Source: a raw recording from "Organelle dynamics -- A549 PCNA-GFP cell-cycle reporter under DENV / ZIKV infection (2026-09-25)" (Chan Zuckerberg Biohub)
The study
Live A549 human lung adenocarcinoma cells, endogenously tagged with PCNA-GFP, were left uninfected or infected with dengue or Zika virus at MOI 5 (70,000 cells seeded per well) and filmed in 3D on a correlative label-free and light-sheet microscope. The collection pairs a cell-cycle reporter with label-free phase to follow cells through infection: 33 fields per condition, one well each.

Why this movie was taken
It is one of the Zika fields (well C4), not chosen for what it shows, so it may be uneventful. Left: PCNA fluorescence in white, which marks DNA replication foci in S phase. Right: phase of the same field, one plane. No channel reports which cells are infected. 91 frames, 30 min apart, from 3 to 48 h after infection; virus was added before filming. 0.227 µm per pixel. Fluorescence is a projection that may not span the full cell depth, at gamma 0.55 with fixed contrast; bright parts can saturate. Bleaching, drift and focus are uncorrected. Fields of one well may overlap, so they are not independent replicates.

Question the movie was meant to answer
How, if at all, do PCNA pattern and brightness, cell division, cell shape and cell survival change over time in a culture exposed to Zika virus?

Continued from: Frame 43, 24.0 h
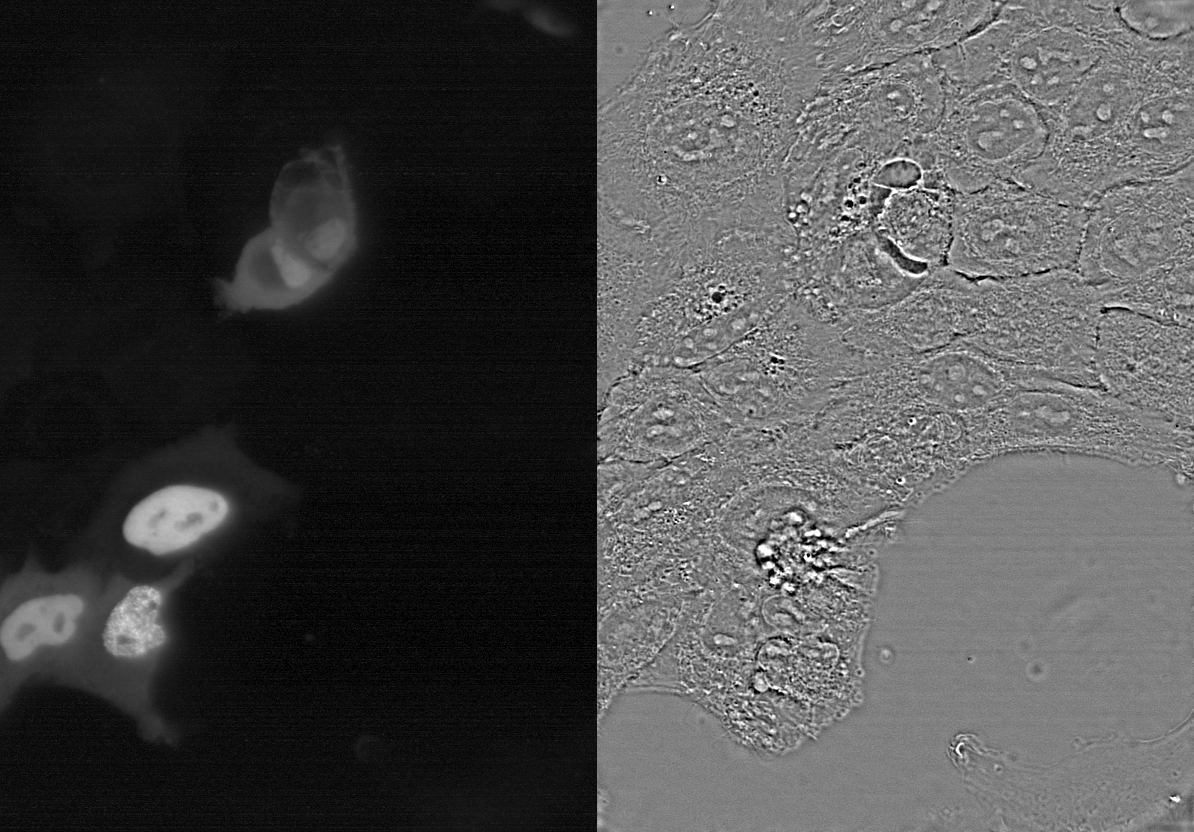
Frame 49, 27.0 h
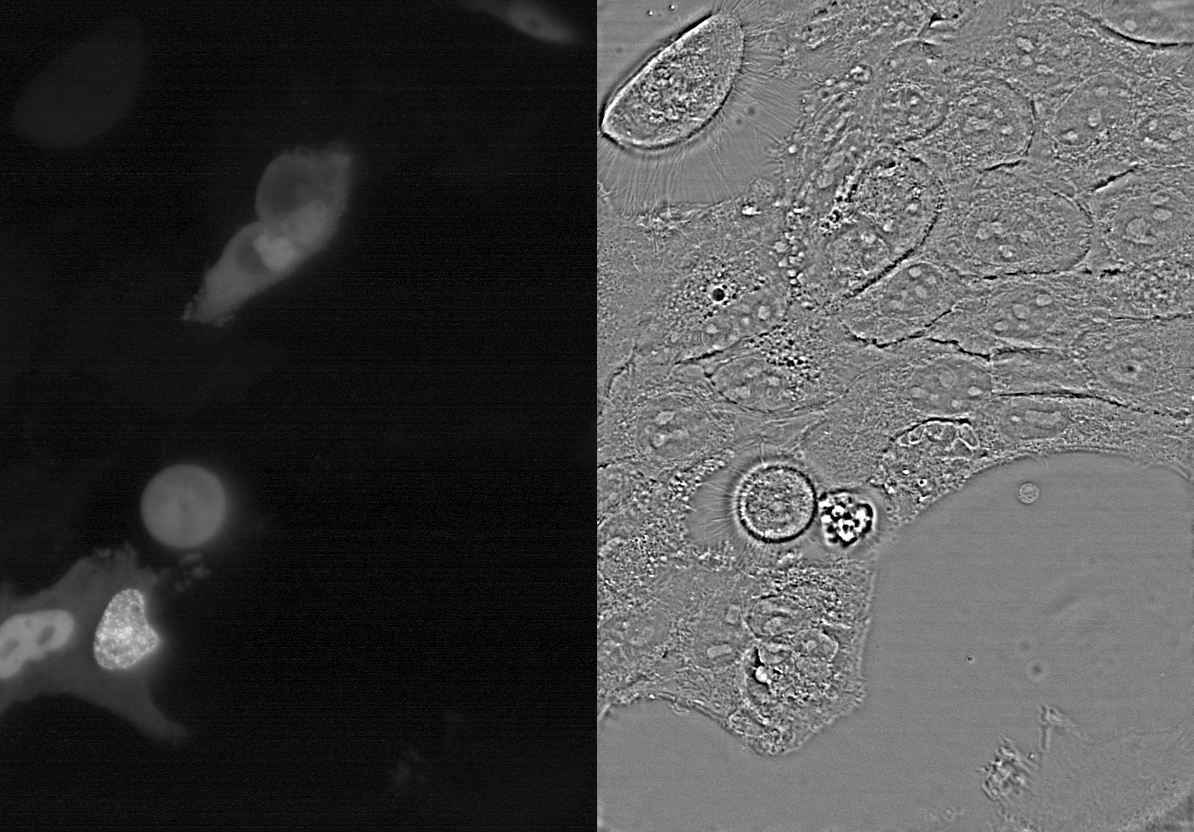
The middle tagged cell has entered mitosis after about 2–2.5 h of G2, so its slow S phase did not stop the cycle. Its nucleus was intact at 24.5 h; by 25.0 h PCNA had spread through the contracting cell, marking envelope breakdown. By 25.5 h the cell was round, with a PCNA-poor bar that is probably the metaphase plate. It is still undivided at 27.0 h, about as long as the uppermost cell took. A delay is possible but not established.

The blebbing cell beside it now looks apoptotic. It shrank into a compact cluster of vesicles by 25.0 h and has not respread, unlike earlier blebbing cells. This is the first probable death, of unknown cause.

The clear spaces around the upper of the uppermost daughters narrowed to crescents and largely closed, so any vacuoles there were transient. The granular, PCNA-poor region beside each nucleus persists, which fits packed organelle membranes better than vacuoles, though an engulfed neighbour is still possible.

The lower sisters remain asynchronous, one replicating and one smooth. A weakly tagged cell at the sheet's far edge was in metaphase at 24.5 h, and a large, faintly tagged cell contracted onto retraction fibres by 27.0 h, probably entering mitosis.

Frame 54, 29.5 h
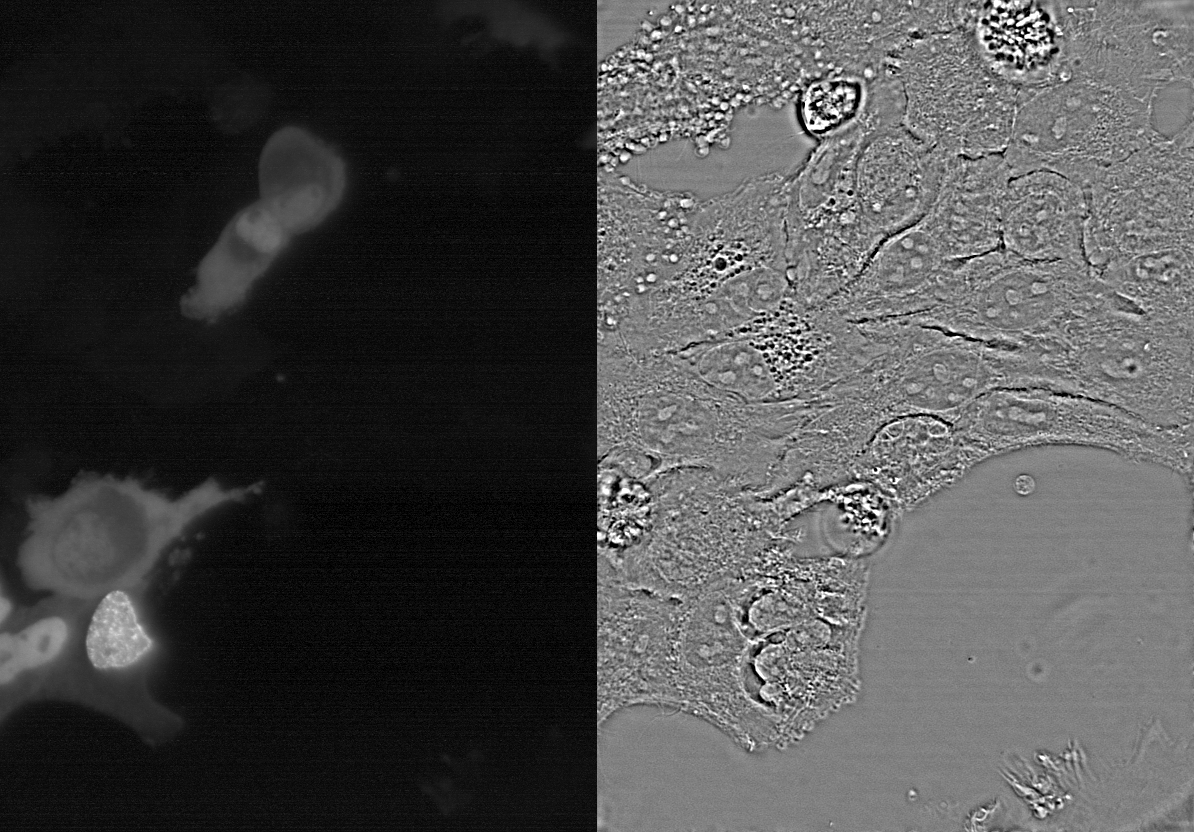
The middle tagged cell has left mitosis, probably without dividing properly. It kept its plate-like bar through 27.5 h, at least 2.5 h after envelope breakdown, which strengthens the case for a delay. By 28.0 h it blebbed into one large body and a small lobe that shows no nucleus and by 29.5 h looks rejoined as a process. The large body respread, and by 29.5 h one PCNA-rich, nucleus-like area lay beside a broad PCNA-poor region within the same rounded outline. Only one nucleus is evident, so mitotic slippage or failed cytokinesis fits, although overlapping nuclei could look similar. The PCNA-poor region resembles that of the uppermost daughters.

Other cells divide promptly: the large faintly tagged cell furrowed at 27.5 h and was flat but bubble-edged by 28.0 h, and a pair in the sheet formed at 28.5 h and flattened by 29.0 h.

Death is probably increasing among weakly tagged cells. Two near the upper margin blebbed abruptly at 28.0 h and have compacted without respreading, and a third blebbed beside the middle cell at 29.0 h. The earlier apoptotic cell grew a clear bubble, suggesting membrane failure. Perinuclear vesicles are also more conspicuous in two cells, probably the daughters of the vesicle-laden cell. The later timing is compatible with Zika cytopathology but does not prove it.

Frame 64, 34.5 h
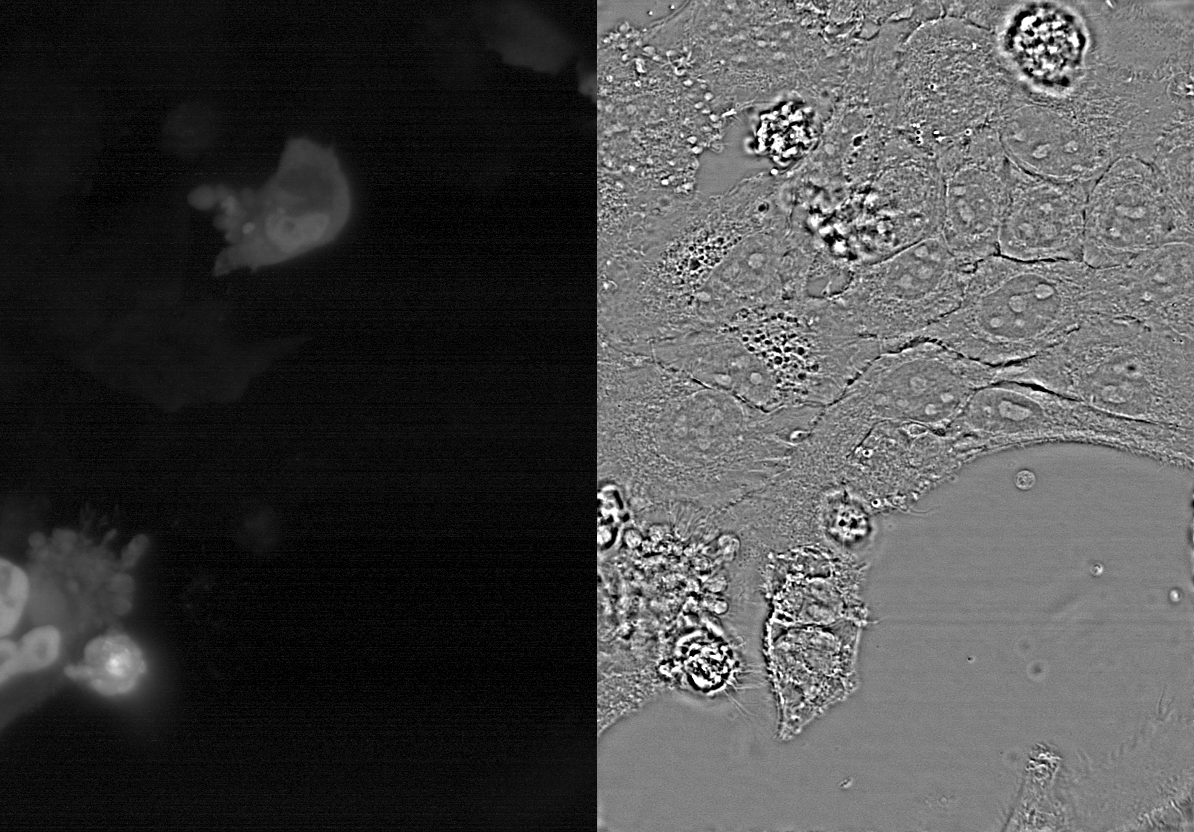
Cell death is now the main change, and it strikes tagged cells at different cycle stages as well as the weakly tagged cells that died earlier. The replicating lower sister still held PCNA foci at 30.5 h, but by 31.0 h it was a cluster of blebs and by 32.0 h a compact body that has not respread. With no rounded mitotic stage seen, it probably died by apoptosis straight from S phase. Its smooth-PCNA sister remains intact.

The middle cell, about 6.5 h after leaving mitosis, spread widely and gained small PCNA-poor vacuoles by 33.0 h, then collapsed into blebs by 34.5 h, probably apoptosis too. Until then its one nucleus lay beside the PCNA-poor region, where PCNA was about half as bright as in the outer cytoplasm and phase was coarsely granular. That fits dense organelle membranes rather than one large vacuole, and viral replication membranes are possible but unmarked.

The lower of the uppermost daughters blebbed from 33.0 h and has broken into lobes; its sister stays spread.

Division has not stopped: a weakly tagged cell was rounded with a metaphase plate at 30.0 h and had flattened by 30.5 h. Both vesicle-laden cells survive, so vesicles do not predict death here. Late timing fits Zika cytopathology, but phototoxicity or other stress could contribute.

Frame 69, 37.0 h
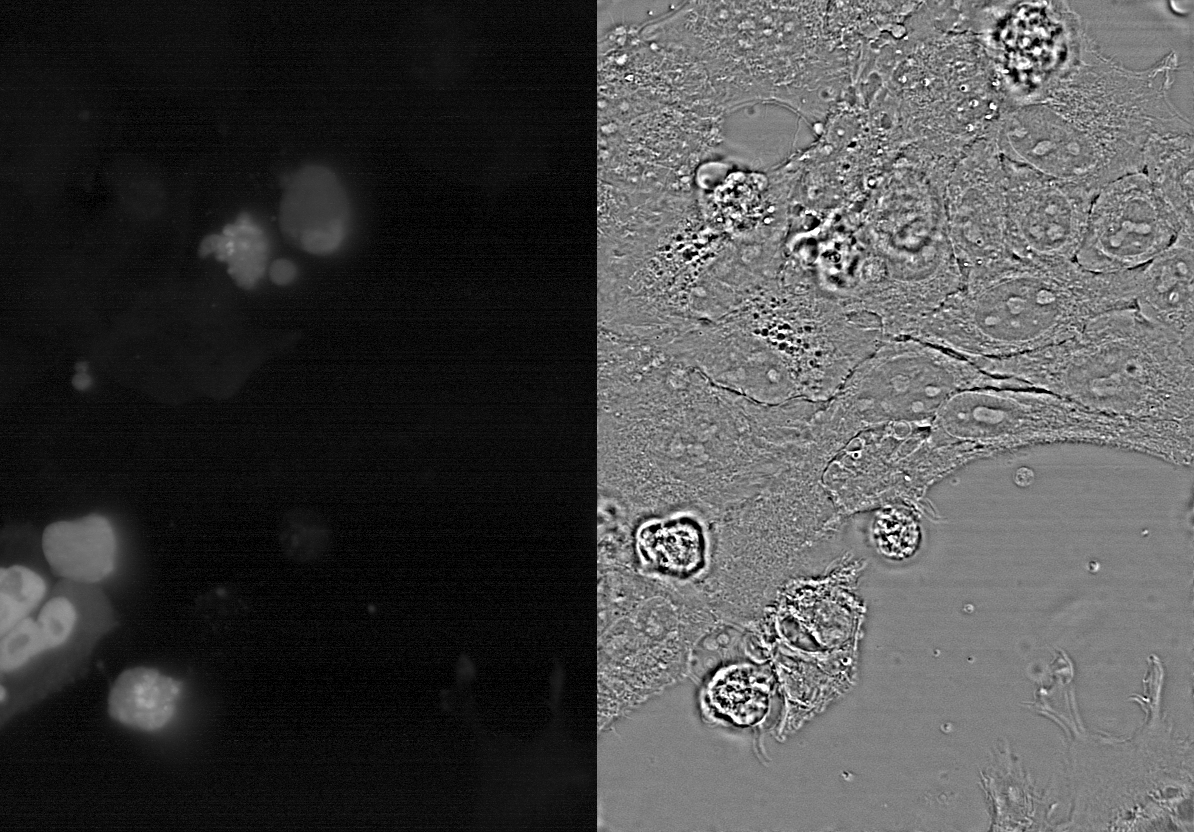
Death continues to spread, now mainly among the brightly tagged cells. The middle cell completed an apoptotic-like collapse: it blebbed through 35.5 h, then shrank into a compact body, smooth-edged by 36.5 h. Its PCNA became concentrated rather than lost, so its membrane probably remains largely intact. The dead replicating sister also stays compact and PCNA-positive, with no sign of respreading.

The surviving uppermost daughter stayed spread until 35.5 h, then retracted sharply by 36.0 h and is now a smooth oval with PCNA through most of its body. It is probably dying like its sister, although mitotic rounding is not excluded. A faintly tagged cell at the upper margin disappeared between 35.5 and 36.0 h, and a gap opened in the sheet nearby, so it either retracted out of the field or lysed.

At the field edge, the smooth-PCNA sister survives with a lobed nucleus, pressed against a second tagged nucleus that came into view at about 31 h; neither has S-phase foci. Most weakly tagged cells, including both vesicle-laden ones, remain spread with clear nucleoli. Since weakly tagged cells also died from 24 h onward, death does not simply follow GFP brightness, and its link to infection stays unresolved.

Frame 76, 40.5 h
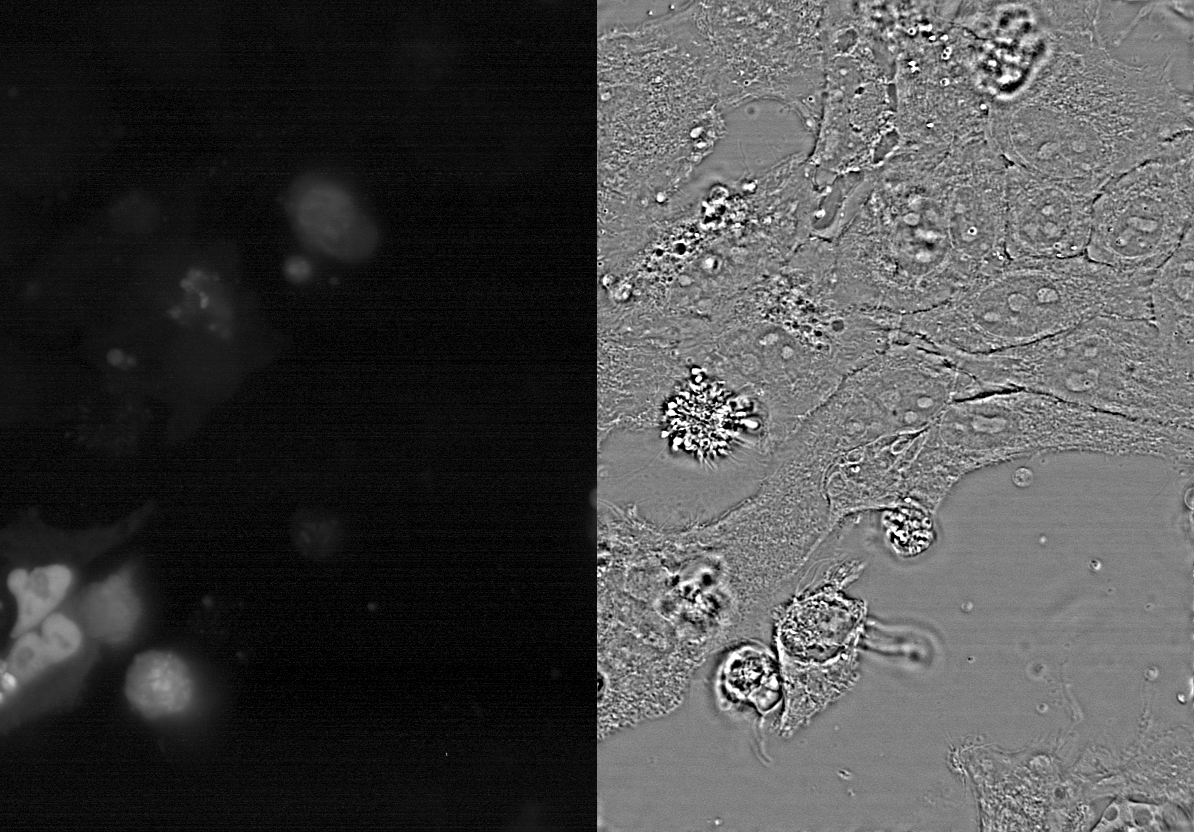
Corpses are now being cleared while a further cell probably begins to die. The lower uppermost daughter's blebbing remains lost most of their PCNA by 37.5 h, consistent with lysis. By 38.0 h PCNA-positive granules overlay the vesicles of an intact neighbour, suggesting that it is engulfing debris, though fragments lying on top would look similar. One of the corpses that formed at 28.0 h, which had grown a bubble, likewise came to rest on the other vesicle-laden cell and broke down by 37.5 h.

The middle cell's body lost its refractile rim by 39.0 h, then dimmed and deformed, so membrane failure or engulfment is likely.

A weakly tagged cell, still spread at 39.5 h, had contracted into blebs by 40.0 h as a gap opened beside it. With no rounding seen, apoptosis is likely, again in a cell with little GFP, though blebbing mitotic exit remains possible.

The other uppermost daughter remains an unblebbed oval with internal texture, so I called its death too early; survival or enclosure by a neighbour is possible. The smooth sister's lobed nucleus and the nucleus against it stay free of S-phase foci.

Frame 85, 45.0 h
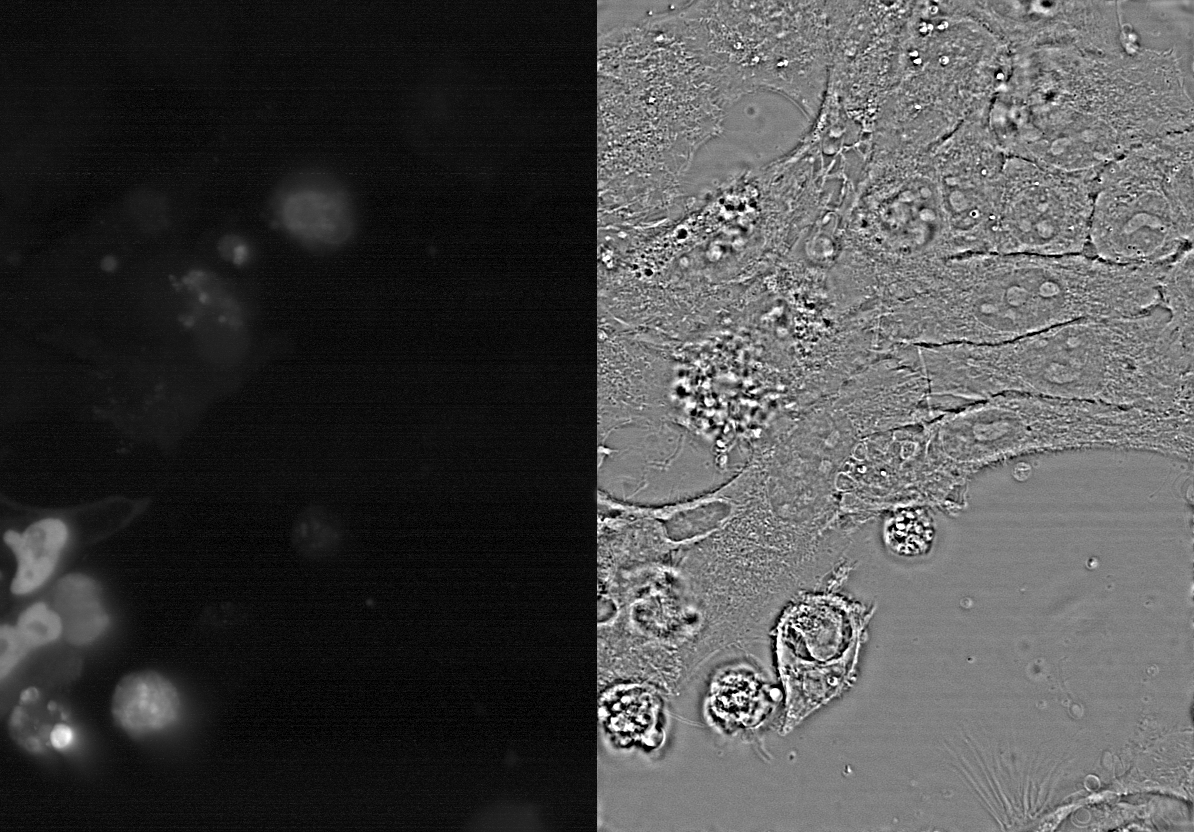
Apoptotic remains are breaking down while the surviving sheet stays intact. The weakly tagged cell that blebbed at 40.0 h has not respread in 5 h. Its tight burst of blebs loosened from 42.0 h into a broad granular mass, which favours apoptosis followed by membrane failure over mitotic exit. The corpse at the upper margin likewise lost its compact form between 44.0 and 45.0 h.

Beside the smooth sister at the field edge, PCNA-positive fragments gathered into a lobed body by 44.0 h with one intense globule, probably another apoptotic cell, whose origin lies outside the field. The sister's lobed nucleus and the one against it stay smooth, without foci, so they are not replicating.

The middle cell's body still holds PCNA amid swollen material in spread cytoplasm, so engulfment now seems likelier than lysis. The oval uppermost daughter rounds without blebbing; its fate stays open.

A cell at the lower margin retracted by 45.0 h, leaving fibres. I see no clear divisions, but most weakly tagged cells retain distinct nucleoli.

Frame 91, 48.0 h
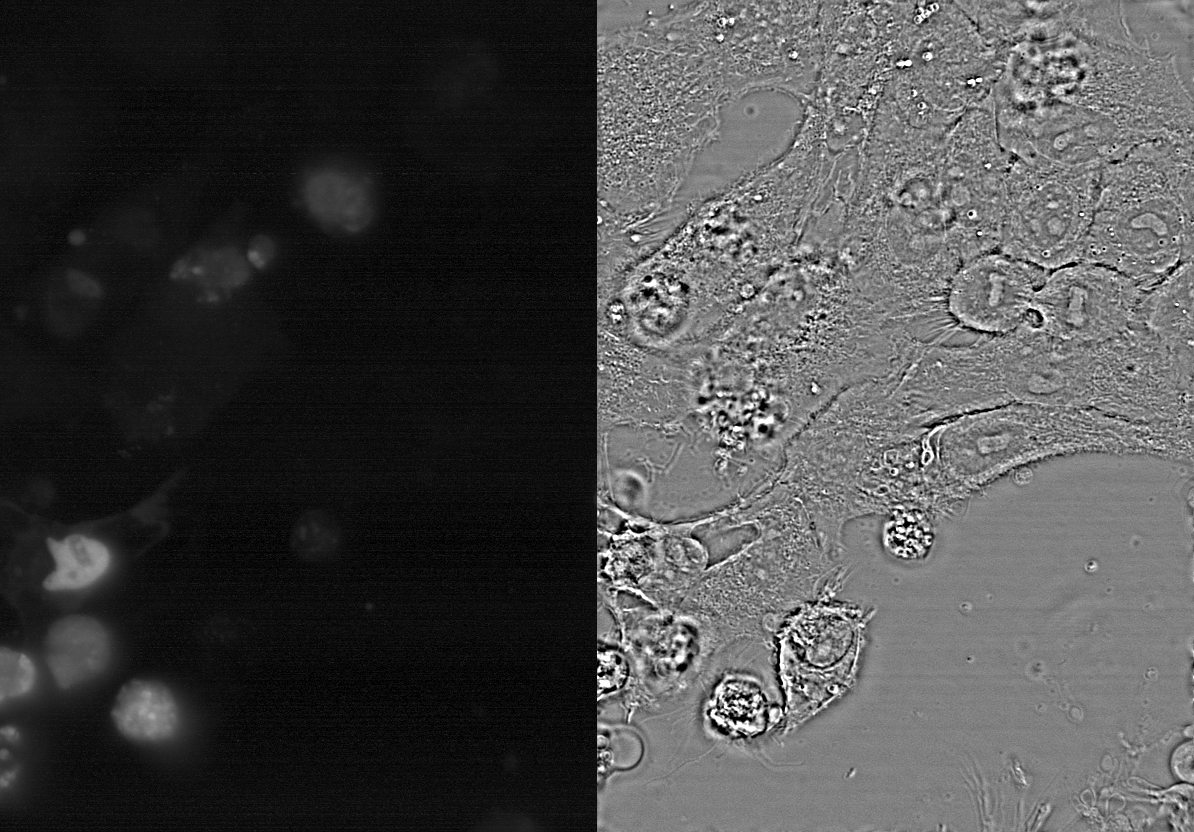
The smooth-PCNA sister has died at the edge cluster, about 32 h after its birth and without replication foci at any time it was seen. Its lobed nucleus still had a clear outline at 45.0 h, but by 45.5 h PCNA filled a blebbing body, compact by 46.0 h and not respread, so apoptosis is likely. The neighbouring nucleus above it stays smooth around its nucleoli without foci. The dimmer, rounded body between them is what remains of the middle cell, still holding PCNA more than 13 h after it collapsed. The corpse of the replicating sister's neighbourhood persists, and another nearby carries a large clear bubble, suggesting membrane failure.

Division has not stopped: one cell in the spread sheet kept a nucleus with clear nucleoli through 47.0 h, lost it by 47.5 h, and by 48.0 h was a furrowed pair with a parallel chromatin bar in each half, which is late anaphase or telophase. A marginal cell retracted onto fibres at 47.0 h and respread, so contraction is still reversible.

The oval uppermost daughter's fate remains open. Late death therefore coexists with survival and a normal-looking division; without infection status in this field, Zika remains a plausible but unproven cause for any one cell.

